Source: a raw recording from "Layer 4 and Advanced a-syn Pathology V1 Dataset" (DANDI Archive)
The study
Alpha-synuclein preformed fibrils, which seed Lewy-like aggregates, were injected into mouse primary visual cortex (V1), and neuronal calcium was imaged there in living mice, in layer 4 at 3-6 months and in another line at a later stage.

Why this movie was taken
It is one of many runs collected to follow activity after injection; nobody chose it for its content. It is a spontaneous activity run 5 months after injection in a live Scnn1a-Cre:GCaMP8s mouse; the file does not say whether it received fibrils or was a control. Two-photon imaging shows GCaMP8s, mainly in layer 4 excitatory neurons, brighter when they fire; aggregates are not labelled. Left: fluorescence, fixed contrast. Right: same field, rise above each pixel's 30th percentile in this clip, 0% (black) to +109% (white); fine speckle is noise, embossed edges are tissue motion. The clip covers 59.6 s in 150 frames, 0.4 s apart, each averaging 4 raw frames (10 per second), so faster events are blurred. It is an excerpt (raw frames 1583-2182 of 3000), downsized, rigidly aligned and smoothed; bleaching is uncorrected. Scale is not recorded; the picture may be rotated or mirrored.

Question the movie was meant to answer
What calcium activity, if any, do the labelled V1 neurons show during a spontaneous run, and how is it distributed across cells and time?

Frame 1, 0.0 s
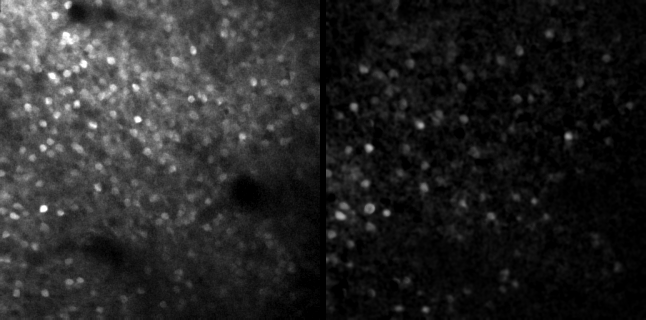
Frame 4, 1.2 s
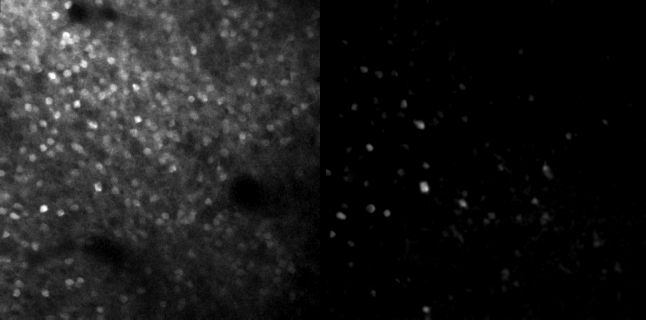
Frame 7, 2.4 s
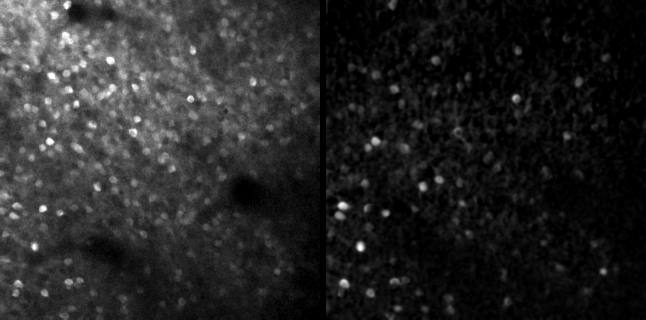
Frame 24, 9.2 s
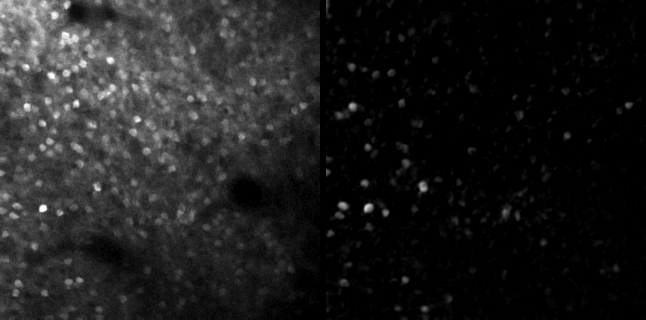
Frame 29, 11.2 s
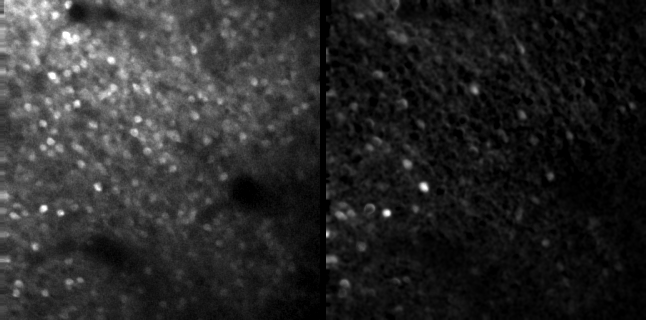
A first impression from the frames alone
The active set at the end partly returns to the set active at the start, after a middle period dominated by other cells. Seen: the soma that bursts at 1.2 s appears to be the same one that is strong at 10.0-11.2 s and again at 53.2-59.6 s, and it is faint or absent in most sheets between about 16.8 and 49 s. A near neighbour that is strong at 2.4-4.8 s is visible again at 52.4-56.0 s. An edge soma strong at 4.8 s returns at 54.8-57.6 s. The soma strong at 11.2-16.8 s reappears weakly at 52.4-53.2 s. The notes treat these as separate events. The summary's statement that strong sets hardly overlap was based on four chosen times and would miss this. Inference: layer 4 may re-engage a loose ensemble tens of seconds later, or move between slow states (roughly 0-20, 21-48 and 50-60 s). The main rival is slow axial drift that leaves and then returns to the starting depth. The ring-shaped cell can be found in all three periods, which argues against a large drift but not a small one.

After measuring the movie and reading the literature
A few neurons return; no group return shown
In one minute of spontaneous activity in mouse visual cortex, a few cells that fired early fell quiet for about half a minute and fired again at the end, but among the clearly active cells the early group did not return more than chance predicts.

Tests that could not be run come first: no depth stack, behaviour, treatment label or full 300 s recording was available. The depth check that could be run came out against the finding: texture outside active cells tracks activity similarity (r=0.89), though other movies behave similarly.

The question was whether the layer 4 cells active at the start of this minute return as a group at the end. What is seen is that some single cells do. After local registration and background subtraction in 325 somata, the cell bursting at 1.2 s stays below 27% above baseline between 16.8 and 49 s and fires again from 50.8 s. A neighbour returns weakly; an edge soma also returns; a fourth cell returns but was not silent between. Three matched footprints show the same somata. The two cells best matching the touching pair do not return, and the best match to the ring-shaped cell has no clear event.

The group claim is not supported. With the clip's own baseline, 3 of 189 active cells fit early-and-late-but-not-middle, against 5.7 expected, and overlap is at chance for nine window choices. At higher thresholds no baseline yields an excess over mirror-shift surrogates. Fast rises show none (p=0.79), in a test that detects about 15 of 61 injected returners but not 10.

Several results go the other way. A lower baseline with a low threshold gives 15 of 228 cells against about 8 expected (p 0.001-0.018). Graded similarity is borderline (p 0.04-0.08), and a cluster of rises near 51 s is enriched in early cells (p=0.037, post hoc). So a weak return exists in small signals. It vanishes when slow components of low-activity cells are removed, and one of three vessels changes mid-clip and recovers, which fits a small focus change but does not prove it.

Other movies are inconsistent: one of three has an excess of the profile (9 against 2.8), perhaps because fewer of its cells are active mid-clip; one has none, and one has fewer returns than expected.

Averaging and alignment cannot make a fixed soma rise within a second; the excerpt does set what counts as start and end. The simplest reading is slow, largely independent episodes with chance recurrence. Slow single-neuron rate changes and spontaneous visual cortex ensembles are already described; nothing new is established, and no disease claim is possible.

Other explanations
1. Small axial (focus) or baseline change producing the weak return: about 20% as the main account of the excess seen at low threshold; under 10% for the named cells.
For: the first reader's own refuting condition is met - similarity of texture outside active somata tracks activity similarity (r=0.89 at lags of 16 s or more), and it dips at about 26-36 s (0.98 to 0.94 to 0.97). The excess is confined to weak changes and goes when two slow components of low-activity cells are removed (p=0.70; this may also remove real activity). One vessel of three shrinks 4-6% mid-clip and recovers.
Against: the coupling is 0.75-0.81 in the other movies, so activity may leak into the mask; two vessels do not follow; quiet-cell first component barely exceeds surrogates (0.269 against 0.253) and is not a simple leave-and-return; named cells rise within 0.8 s with unchanged footprints. No z-stack, so undecided.

2. A real loose subgroup or slow state returning: about 12%. For: three early cells rise at 50.8-51.6 s; the weak excess above. Against: no excess in strong or fast events, main pair missing, other movies inconsistent.

3. Different cells or misregistration: about 2%. Against: footprint r 0.95-0.99.

4. Shared population rate, fewer cells active mid-clip. In other2 this fits (fraction above 0.4: 0.060 first, 0.025-0.034 middle, 0.040 last) and may explain its excess (inference). In the main movie the fractions are flat (0.059-0.074), so not there.

5. Arousal, movement or fibril effect: not testable; no behaviour or treatment recorded.

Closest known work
PMC6458908 (opened, passages only) is nearest: in mouse prefrontal cortex single neurons change rate over tens of seconds, partly tied to arousal and with some anticorrelated; it cites positive and negative arousal coupling in V1. Same: slow, cell-specific changes. Differs: electrophysiology, frontal cortex, 1.5-3 h recordings.

PMC8376248 (opened, passages only): stable and transient spontaneous ensembles in mouse visual cortex. Differs: layer 2/3, days to weeks, statistical ensembles, no fibrils.

PMC8643497 (opened, passages only): fibril-seeded mice, layer 2/3 somatosensory cortex; more spontaneous activity and whisking-linked synchrony, no correlation difference at rest. No test of ensemble return.

PMC7318612 (opened, passages only): axial shifts of microns give false changes of either sign in V1 synapses within 60 s; supports rival 1, though somata are larger.

Left as new: nothing established. Return of a layer 4 group over tens of seconds would be a new detail only if shown.

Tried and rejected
Needed tests that could not be run: the full 3000 raw frames, a z-stack, behaviour, treatment, and the same cells in another run (no field match, peak correlation 0.10).

- Circular-shift surrogates (p=0.54) wrap clip ends together and inflate the null; not relied on.
- Early-late minus the mean of the other two pairs gave p=0.001 and p<0.001 to 0.008 in most main-movie variants, including fast rises at 0.008. Not taken as return: quiet cells and neuropil annuli give p<0.001 too, and it reflects strongly negative middle correlations, not positive early-late ones.
- other3 after component removal gave early-late 0.52, p<0.001, but quiet cells there were -0.53 beforehand, so it may be a subtraction effect.
- Baseline choice: the 50th percentile forbids cells active most of the time and biases against overlap; the 10th biases towards it through unequal cell amplitudes, only partly corrected by mirror-shifts. All are reported.
- Many tests were run without correction.
- Processing: four-frame averaging, rigid alignment and smoothing cannot create sub-second returns in a fixed soma, and I did not measure from the right panel (used only to locate the edge soma). The 60 s excerpt limits what 'return' means: one leave-and-return is not evidence of repetition, and start and end are set by the excerpt.

